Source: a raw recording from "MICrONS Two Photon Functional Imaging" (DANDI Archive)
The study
Excitatory neurons in about a cubic millimetre of one male mouse's visual cortex (75-81 days old), at the junction of the primary and three higher visual areas, were imaged over several days with a two-photon mesoscope. The same tissue was later reconstructed by electron microscopy, to relate neurons' visual responses to their wiring.

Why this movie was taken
It is one of many scans made to collect visual responses; nobody chose it for what it shows, and it may be uneventful. The mouse is awake and head-fixed on a treadmill. Excitatory neurons express GCaMP6, brighter as calcium rises with firing. Single fluorescence panel: one plane 600 µm deep, 1100 x 620 µm, 2.5 µm pixels. 188 frames cover 0-59.38 s (about 0.32 s apart), each averaging 2 raw frames, with slight smoothing, fixed contrast and no motion or bleaching correction. Screen: rendered first-person 3D scene until 3.8 s, then oriented noise drifting in a series of directions, in blocks starting at 3.9, 18.9, 34.0 and 49.0 s, the last running past the end. Individual direction times are not given. Treadmill speed is listed as 0.0 cm/s throughout; pupil size is not listed. The picture may be rotated or mirrored.

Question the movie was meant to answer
Which neurons in this plane change in brightness, when, and is there any relation to what is on the screen?

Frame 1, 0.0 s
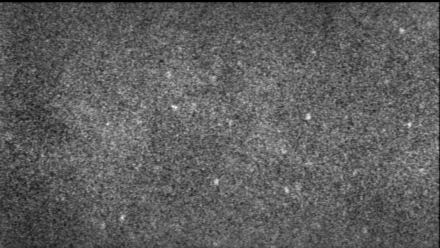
This plane cuts through excitatory neurons 600 µm below the surface of mouse visual cortex, probably in layer 5, where pyramidal cells gather input from thalamus and other cortical layers and send output to other cortical areas and subcortical targets. When such a neuron fires, voltage-gated channels let calcium into the soma; GCaMP6 binds it and brightens within a fraction of a second, then fades over roughly a second or so, making brightness a slow, indirect readout of spiking. In mouse visual cortex many cells prefer particular orientations or directions of motion, so the drifting noise starting at 3.9 s should drive different subsets in turn, while behavioural state can also change their gain.

For now the mouse is viewing the rendered scene and is listed as stationary. Around ten compact, roughly soma-sized spots, scattered well apart, stand out from a diffuse haze that is probably neuropil plus out-of-focus fluorescence. Two lie in the close-up. They may be neurons that are firing, or cells with high resting calcium or heavy indicator expression; one frame cannot separate these. Most neurons are indistinguishable from the background, which fits sparse activity but, at this depth and noise level, does not prove silence.

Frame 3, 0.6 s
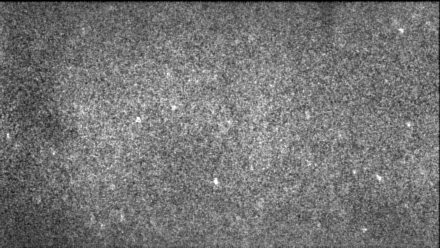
Different neurons are taking over as the brightest while the mouse still views the rendered scene, more than three seconds before the drifting noise, so these changes cannot be responses to it. One soma at the left of the close-up is indistinct at first, faint at 0.3 s and clear by 0.6 s. Another, toward the right of the plane, follows the same course. That stepwise rise fits calcium building up during a few spikes, probably spontaneous or scene-driven. The cell at the bottom of the close-up also brightens by 0.3 s and stays bright.

Meanwhile, a neuron right of centre dims in steps, as expected when firing stops and calcium is cleared. One below it is lost within 0.3 s, faster than GCaMP6 usually decays, so noise or a small axial brain movement is likelier there. Several other cells persist in place, which argues against a large shift. The haze brightens by roughly a quarter, perhaps from neuropil activity, but motion could also contribute.

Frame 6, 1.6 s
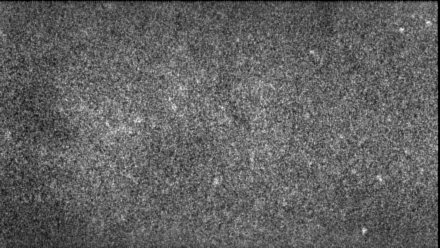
Several neurons that were bright are losing calcium, probably because their firing has slowed and pumps and exchangers are clearing it from their somata. The cells at the left and bottom of the close-up, and the right-hand cell that had risen stepwise, fall unevenly by about a quarter to a third over a second, yet all remain visible at 1.6 s. That partial fall fits GCaMP6 decay with perhaps some continued spiking. The haze darkens too, so reduced neuropil activity or a small axial movement may contribute.

Not every cell follows. A neuron near the upper right corner, only faint at 0.6 s, is clear by 1.0 s and stays so through 1.6 s, the best candidate here for a new calcium rise. Its bright neighbour persists, and a cell near the lower right, already visible at 0.6 s, is at its brightest at 1.6 s. The mouse is still viewing the rendered scene, so none of this is a response to drifting noise.

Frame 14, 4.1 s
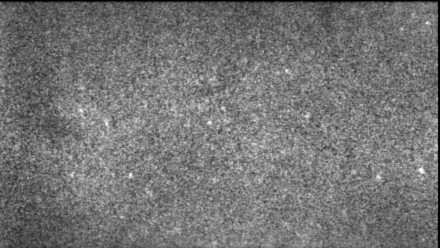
A neuron at the right edge of the plane is building up somatic calcium, probably through repeated spikes. It is indistinct at 1.6 s, clear by 2.5 s, and after a weaker stretch brightest around 3.8-4.1 s. Because its rise begins over a second before the drifting noise, the noise cannot have started it; scene drive or spontaneous firing remain possible.

Two others, one to its left and one in the lower left, also emerge by 2.5 s, then weaken unevenly. A neuron just below centre falls by about half between 2.2 and 4.1 s, as expected when spiking slows. The lower-right cell that peaked at 1.6 s lingers until about 3.2 s, the slow tail of a calcium transient.

The noise has run only 0.2 s at 4.1 s. A neuron above and right of centre is newly clear, but one frame cannot establish a response. The haze jumps by almost a third within 0.3 s, almost everywhere at once. Neuropil activity driven by the change of scene would fit, but a similar rise at 0.6 s had no such trigger, and movement remains possible.

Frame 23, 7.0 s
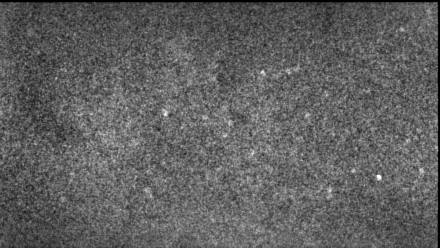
Within about a second of the drifting noise starting, the neuropil haze surges and several neurons begin calcium rises that outlast single frames, so these are the first plausible visual responses here. The haze peaks at 4.4-4.8 s, nearly half above its level before the noise, and is almost back by 7.0 s. Dark and bright regions brighten in the same proportion, which fits tissue fluorescence better than stray screen light. In the upper right of the close-up, a silent neuron switches on between 4.4 and 4.8 s and stays bright to 6.7 s. The lower-right neuron, dim at 4.1 s, is bright by 4.4 s and keeps climbing to 7.0 s, as repeated spiking would keep refilling its soma with calcium. However, it had already been active before the noise.

Others join later: one near centre by 5.7 s, and one above it by 6.4 s. Staggered recruitment would fit cells tuned to different directions, but without direction times or repeats, spontaneous firing remains possible.

The newly clear neuron above and right of centre persists to 6.4 s, so it was real. The right-edge neuron declines unevenly, probably firing less. The lower-right neuron brightens while the haze falls, so it is not simply following the background.

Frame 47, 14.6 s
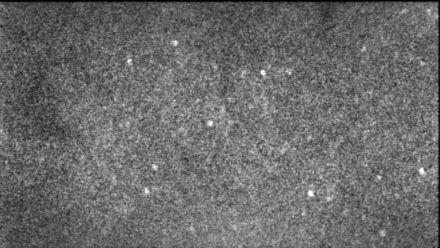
The drifting noise continues, and the active set turns over: some neurons stay loaded with calcium for seconds while others fire briefly or join late. The lower-right neuron stays bright to about 10.8 s, then fades to faint by 14.6 s, as expected when its spiking slows. Its neighbour about 100 µm away, nearer the right edge, strengthens by about half between 7.0 and 10.8 s and holds. Shared haze cannot produce such opposite changes in nearby cells. An axial shift could, but the fixed texture of the plane changes little over these seconds, so separate firing is likelier.

In the close-up, an upper cell is active at 8.3-10.8 s and lost by 12.1 s, a second is clear only at 10.8-12.1 s, and the cell at the bottom left builds up to about 12.1 s and persists. Right of centre, lower in the plane, another rises from faint at 12.1 s to bright at 14.6 s. Three more are newly clear only at 14.6 s, so remain unconfirmed.

Cells tuned to successive directions could produce this hand-off, but so could spontaneous bursts. The neuron above and right of centre stays active throughout, suggesting broad tuning or ongoing firing.

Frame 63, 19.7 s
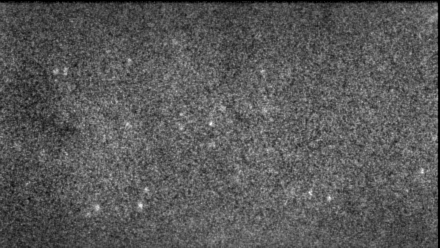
Around the start of the second noise block at 18.9 s, calcium drains from several neurons that had been strongly active while others fill. The neuron above and right of centre and the one lower down, right of centre, both stay bright to 18.1 s, weaken by 18.7 s and are faint at 19.7 s. Their decline therefore begins before the new block, and probably reflects slowed firing and calcium clearance. About 50 µm from the second cell, a neighbour rises from faint to clear by 18.7 s and holds, which dimming haze cannot explain. The brain jerks sideways by about 15 µm at 17.5 s, doubling somata in that one frame, so the listed zero treadmill speed does not mean a motionless animal; the cells return to place by 17.8 s.

At lower left, one neuron dims after 18.7 s as its neighbour brightens, but that neighbour was already visible by 17.1 s. An upper-left pair is clear at 19.7 s, but both members are already visible at 18.7 s, so the new block did not start them. Another lower-left cell brightens only from 19.1 s and is a possible response to the block. The neuron near centre fades after 16.2 s and returns by 18.7 s, suggesting separate bouts of firing. The right-edge neuron persists more weakly.

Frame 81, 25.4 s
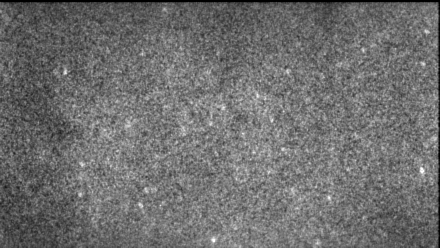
About 3.6 s into the second noise block, a scattered set of neurons fills with calcium almost together. At least four in the upper right, plus one at lower left, are indistinct at 21.6 s and visible by 22.5 s. The topmost fades unevenly and is gone by 25.4 s, as is the lower-left one, whereas one near the right margin strengthens. A shared preferred direction could recruit them, but so could a spontaneous population burst. The right-edge neuron stays bright from 21.6 to 23.5 s, which argues against a focus change at that point; its softer, broader soma at 20.6 s probably does reflect brief movement.

Other cells keep their own timing. A neuron above and right of centre brightens by 20.6 s and fades by 22.5 s, a plausible response early in the block.

From about 24 s the tissue itself probably starts to slide through the imaging plane. The haze climbs by about a fifth by 25.4 s, and the fixed pattern of the plane begins to drift away from what it had been. Two lower-left neighbours that weaken after 22.5-23.5 s, and a cell at the bottom that emerges by 23.5 s and is bright at 25.4 s, could therefore be changing their firing or leaving and entering focus.

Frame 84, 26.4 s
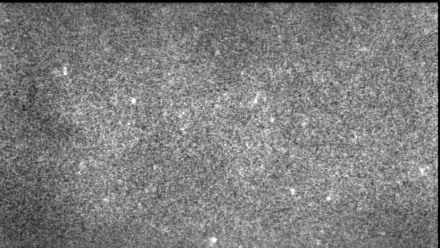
Nearly 7 s into the second noise block, the cells in view are being exchanged, and the cause is probably a slow axial shift of the brain as much as a change in firing. The haze rises steeply, a dark vessel branch at the far left starts to fade, and the fixed pattern of the plane keeps changing without sliding sideways. With a shift of this kind, somata leave and enter focus, so a brightening or dimming no longer reports calcium by itself.

At the upper right of the close-up, a soma indistinct at 25.4 s is faint at 25.7 s and bright at 26.0-26.4 s. Lower in the plane, right of centre, another goes from a faint blur to a compact bright soma by 25.7-26.0 s; blur resolving into a sharp soma is what coming into focus looks like, though several spikes in either cell would also fit. A lower-left neuron dims gradually to faint by 26.4 s and two cells near the upper right margin are almost lost by 25.7 s, through calcium clearance or loss of focus.

The bottom neuron and the upper-left one stay bright. Their persistence shows only that some somata still cross the plane, not that focus held, so none of these onsets can be credited to a drift direction.

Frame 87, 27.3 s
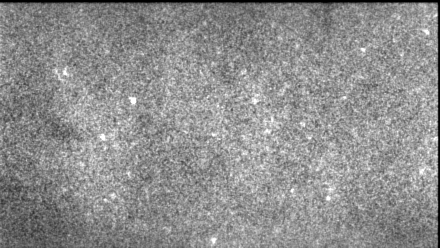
About 8 s into the second noise block the axial shift continues, so the cells brightening here may be entering focus rather than starting to fire. By 27.3 s the plane resembles its earlier pattern and the newly arriving one about equally, and the haze stands more than half above its level at 24 s. In the lower right of the close-up, a soma indistinct through 26.7 s is clear at 27.0 s and bright at 27.3 s. About 120 µm away, the neuron already bright at 26.4 s stays bright. A brief run of spikes, with continued firing in the second cell, would also fit.

Near the upper right corner, one neuron goes from faint to clear by 26.7 s and holds; a neighbour recovers less steadily. Right of centre, lower in the plane, one neuron stays bright to 27.0 s and is weaker at 27.3 s. The right-edge neuron, bright for most of the preceding 20 s, is down to about half its earlier strength, which loss of focus explains as readily as slowed firing. Its decline and the new arrivals together fit tissue moving through the plane, while the bottom neuron is tall or deep enough in focus to remain.

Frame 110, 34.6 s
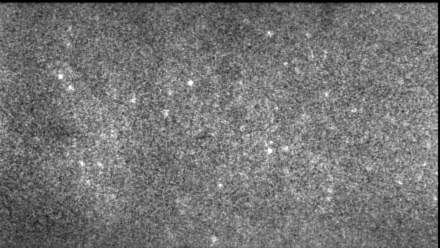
By about 31-32 s the axial shift that began near 24 s has run its course, leaving a largely different set of neurons in view. Hardly any soma bright at 20-23 s remains, the far-left vessel branch stays faded, and the fixed pattern then holds steady. Somata about 10 µm across tolerate a few micrometres of axial movement [PMC7318612], so the brain or focus probably moved by something like a soma's diameter. The haze, highest at 30.5 s, probably rose partly because brighter tissue entered focus.

A local group just right of centre appears during this change. One soma is bright from 27.6 s, an adjacent one joins by 28.9 s, and by 30.5-31.1 s two more are bright, all within about 70 µm. Staggered entry into focus could produce this sequence, so it is not evidence of firing in turn. Once the plane is stable, the first weakens by 33.0 s while a later recruit is still bright at 34.6 s, which does suggest separate activity.

At 34.6 s, 0.6 s into the third block, an upper-left pair is clear. These are different somata from the pair seen at 19.7 s, 10-40 µm away, and both are already visible at 34.0 s, so they show no repeated block-onset response. A cell left of centre brightens too, but was active before the block.

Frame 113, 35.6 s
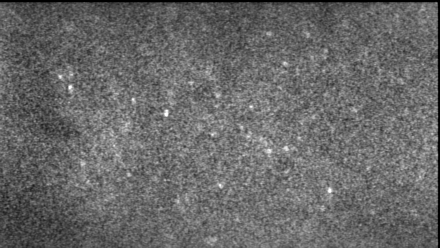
Around the start of the third noise block, a neuron in the lower right loads with calcium, probably through repeated spikes. Its soma is first visible at 33.7-34.0 s, dips at 34.6 s and is bright by 35.6 s. Because the rise begins at or before the block's start, the new noise cannot have triggered it, though it may have sustained it. In the right of the close-up, another soma stays faint or indistinct until 35.2 s and is bright at 35.6 s, 1.6 s into the block. A quick burst could do this, but it rests on one frame.

The upper-left pair stays active, with the lower cell becoming the brighter, so its signal outlasts a single frame. Just right of centre, one member of the late second-block group fades while its brightest soma and a neighbour about 40 µm away hold. The cell left of centre that brightened near block onset falls to just over half by 34.9-35.2 s and keeps declining, a pace that calcium clearance and indicator decay can explain. The haze dims throughout, probably as neuropil activity falls.

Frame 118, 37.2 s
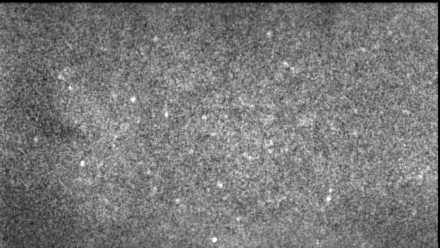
Between about 2 and 3 s into the third noise block, two well-separated neurons load further with calcium over several frames, as repeated spiking would do. The lower-left soma strengthens from 35.6 s, is bright by 36.5 s and holds, while one at the bottom edge sharpens from a faint blur to clear at 36.2 s and bright by 36.8 s. A drift direction could drive both, but so could spontaneous firing. The soma at the right of the close-up that switched on at 35.6 s remains bright to 37.2 s, so that onset was a real transient and stands as a plausible response within the block. A third cell, left of centre, is also brighter by 36.8-37.2 s, though it was already visible and flickers on the way.

Meanwhile the lower-right neuron dims unevenly over about a second, consistent with slowed firing and calcium clearance. A soma about 20 µm away appears by 35.9-36.2 s and is the brighter of the two by 37.2 s; tiny axial movement could contribute to such a close hand-off. The group just right of centre fades further, even as the surrounding haze brightens, which fits disengagement. The upper-left pair lasts to 36.8 s, then weakens.

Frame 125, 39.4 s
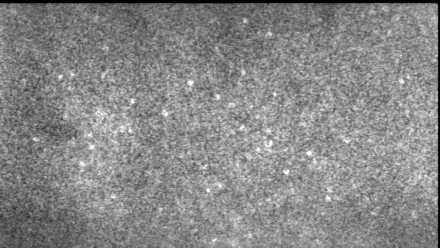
About 4 to 5 s into the third noise block, one set of neurons winds down as another fills with calcium. In the close-up, an upper soma goes from indistinct at 37.5 s to bright at 37.8 s and stays so to 39.4 s; that fast rise and sustained signal suggest a burst followed by continued spiking. Right of centre, one neuron is clear by 38.1 s and holds, and another lower down builds up by 39.1 s. Nearby, what looks like a bright rim around a darker middle at 39.4 s spans more than 20 µm, too wide for one soma; it is probably two or more adjoining neurons.

The bottom-edge and lower-left neurons fade over one to two seconds, consistent with slowed firing and calcium clearance. The close-up's left soma dims too, while its neighbour flickers but persists. The plane as a whole is stable, so focus change is unlikely to explain these exchanges. A new drift direction could cause this hand-off, but spontaneous activity remains possible. Several cells clear only at 39.4 s are unconfirmed.

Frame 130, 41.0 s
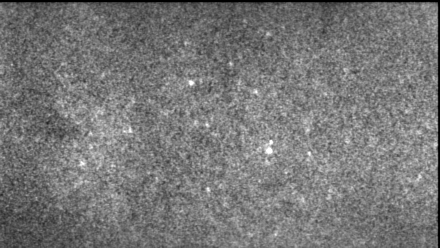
Between about 5.4 and 7 s into the third noise block, one neuron right of centre, at the right edge of the close-up, loads steadily with calcium, probably through sustained or bursting spikes. Its soma is only a faint bar at 40.0 s, compact and bright by 40.3 s, and one of the two brightest in the plane by 41.0 s. The haze dims meanwhile, so background cannot explain the rise. A neighbour about 20 µm away stays bright from 40.0 s without growing comparably, which suggests separate firing.

Elsewhere the active set thins. One lower neuron right of centre and the close-up's upper-left one fade over about a second, as calcium clearance predicts. Others drop abruptly, so slight axial movement may contribute, although the neuron at the close-up's top edge stays bright. A new direction could shift recruitment this way, but so could spontaneous firing.

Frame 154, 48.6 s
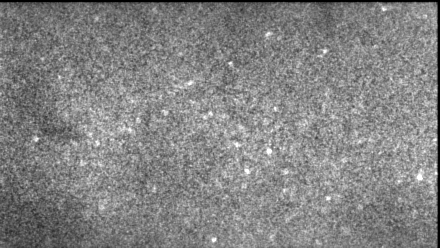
Through the second half of the third noise block, activity passes between nearby neurons right of centre, probably as some firing bouts end and others begin. The brightest soma stays loaded throughout, sagging only partly between 42.2 and 46.0 s and recovering by 47.3 s; its minimum falls in a softened frame, so movement may account for some of the dip. Its close neighbour is lost by 43.5 s. A third cell, about 65 µm away, is clear by 42.5 s, bright to 45.1 s and gone by 47.3 s. Dimming haze cannot explain such opposite changes, and the plane is steady.

A neuron near the right edge, silent at 45.1 s, loads by 45.4-46.0 s and stays bright, implying continued spiking; another at the very margin is bright from 41.9 to about 47 s. The close-up's lower-left cell fades after 43.5 s. A neuron in the upper right is active by 47.3 s and holds. Successive directions could recruit these cells, but so could spontaneous firing. Several others are clear only at 48.6 s; being visible before 49.0 s, they cannot have been started by the fourth block.

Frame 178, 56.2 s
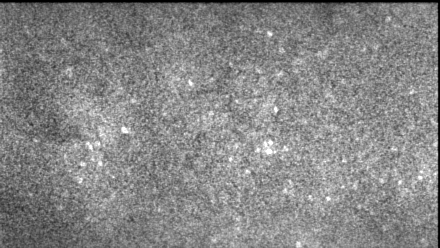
In the fourth noise block, a tight cluster right of centre engages step by step. One soma is already bright at 48.6 s, a neighbour joins by 51.1 s and a third by 52.4 s, all within about 50 µm, and all remain visible to 56.2 s. Calcium sustained for seconds implies repeated firing. The somata lie where the late second-block group appeared, so they are probably the same cells; here the plane is steady, and their overlap in time is better evidence of shared activity than that first appearance was. Tuning in mouse primary visual cortex is mostly intermixed but weakly clustered over tens of micrometres [PMC4974656], so similar tuning is possible, and a spontaneous local burst also fits.

Left of centre, two neurons are bright by 49.9 s, 0.9 s into the block, and fade after 51.1 s. One starts to rise about half a second after the block begins, the cleaner candidate for an early response. The other was visible from 48.6 s, before the block; it lies where a soma also lit up 0.9 s into the first block and 1.6 s into the third, but not early in the second. Farther left, several more somata, one active since 51.1 s, form a loose active group by 54.9 s and hold.

The right-edge neuron and a lower cell in the close-up weaken late as these groups fill, so shared haze alone cannot explain the hand-off.

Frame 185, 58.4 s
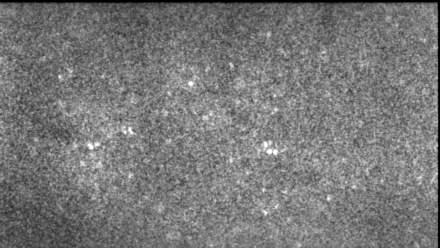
Between about 7 and 9.4 s into the fourth noise block, clustered neurons keep firing while isolated ones wind down. At the right edge of the close-up, a second soma, about 15 µm from one already bright, loads from faint at 56.5 s to bright by 57.8 s and is the stronger of the two at 58.4 s. Its stepwise rise suggests repeated spikes, although small axial movement could contribute to the final swap. The cluster right of centre stays active, with another member standing out by 58.4 s. Because the haze dims meanwhile, these signals are not borrowed background.

A neuron near the top fades over about a second after 57.2 s, as calcium clearance predicts, and two lower somata in the close-up weaken unevenly.

An upper-left pair emerges by 57.8 s and persists. One member lies where a soma was bright around the start of the third block; its activity 8.8 s into this block shows it is not tied to block onsets, leaving direction tuning or spontaneous firing.

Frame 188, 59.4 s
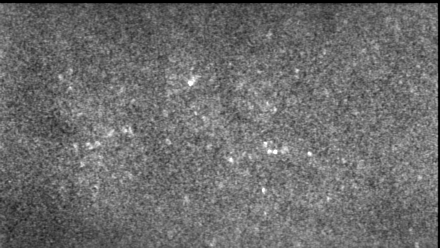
Between about 9.4 and 10.4 s into the fourth noise block, firing spreads to neurons around the cluster right of centre. Three somata, each roughly 90-100 µm from it on different sides, load with calcium together. The right-hand one is indistinct at 58.4 s, faint at 58.7 s and bright by 59.4 s; the lower one strengthens from faint over the same second, and the left-hand one, weakly active since about 56 s, reaches its brightest. These successive rises fit several spikes per cell, and the dimming haze cannot explain them. The cluster's two brightest cells persist, which argues against a large focus shift.

The lower-left pair in the close-up weakens unevenly, probably as firing slows, while the neuron at its upper right stays bright.

A new drift direction could recruit the three cells, but so could spontaneous firing. Across the minute, active sets turn over within blocks as well as near their starts, and the largest change of all, at 24-31 s, was mainly tissue moving through the plane. Without direction times, repeats or axial correction, no neuron here can be firmly tied to the screen.

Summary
Excitatory neurons 600 µm deep, probably in layer 5, take up calcium when they spike. GCaMP6 brightens with it, then fades over about a second or more as calcium is cleared. At any moment a small set of scattered somata stands out from a haze that is probably neuropil and out-of-focus fluorescence. Neurons were already turning over during the rendered scene (0-3.8 s). As the noise began, the haze surged by nearly half at 4.4-4.8 s and soon fell back; the lower-right neuron stayed loaded from 4.4 to 10.8 s, then faded as others filled.

The largest change is not firing. From about 24 to 31 s the tissue slid axially through the imaging plane: the haze rose by about two thirds, a vessel branch faded, and most somata were exchanged without moving sideways. Of 46 somata clearly seen before 23.5 s, only 5 were clearly seen after 31.4 s, about a tenth, against roughly half between comparable spans after the shift and 8 of 19 before it. In the new plane, one neuron right of centre loaded by 41.0 s and stayed bright, and in the fourth block a tight cluster there built up at 48.6-52.4 s, with cells around it joining by 59.4 s. Treadmill speed was zero, so running does not explain these changes, but the brain still moved: a 15 µm sideways jerk at 17.5 s lasted one frame.

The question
Partly. Within each stable stretch (about 4-24 s and 31-59 s) the movie shows which somata change and roughly when, and neighbours often change in opposite directions, as at 7.0-14.6 s. Onsets between 24 and 31 s, including the group right of centre at 28-31 s, cannot be separated from entry into focus. No relation to the screen is established. The best candidates are a left-of-centre cell silent until it switched on 0.9 s into the first block, and another rising about half a second into the fourth. A soma at the first cell's location also lit up 1.6 s into the third block and around the fourth, but there it was visible just before the block, and it stayed silent early in the second. Other apparent onset responses fail: the upper-left pairs at the second and third blocks are different cells, all visible before the block began, and the lower-right cell bright at 35.6 s had started by 33.7-34.0 s. The haze surge occurred only at the first block, and the haze fell or held at the other three. Direction times, repeats and axial motion correction are missing.

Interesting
1. Adjoining somata right of centre are active together: a bright pair at 41.0 s lies where the later cluster sits at 59.4 s. They could share input, tuning or connections; weak clustering of tuning over tens of micrometres is known in mouse visual cortex [PMC4974656]. I am fairly sure of the joint activity after 31 s, but not of the cause. Registered traces, noise correlations across repeats and the electron-microscopy wiring would test this.

2. Some neurons stay bright for seconds while others flash briefly. This could reflect different cell types, bursting or tuning width, or differences in indicator level. Moderately sure within the stable stretches; deconvolved traces, matched to reconstructed cell types and direction times, would help.

3. The haze changes for at least two reasons. Its brief surge at 4.4 s scaled dark and bright regions equally while bright cells stayed put, which fits neuropil activity, perhaps visually driven or tied to arousal, better than screen light. Its rise at 24-30 s coincided with the axial shift, so brighter tissue entering focus probably contributed; a change in posture or arousal could lie behind the movement. Moderately sure of the first, surer of the second. Pupil and body video, a reference volume around this plane, and the simultaneously recorded depths would separate these.

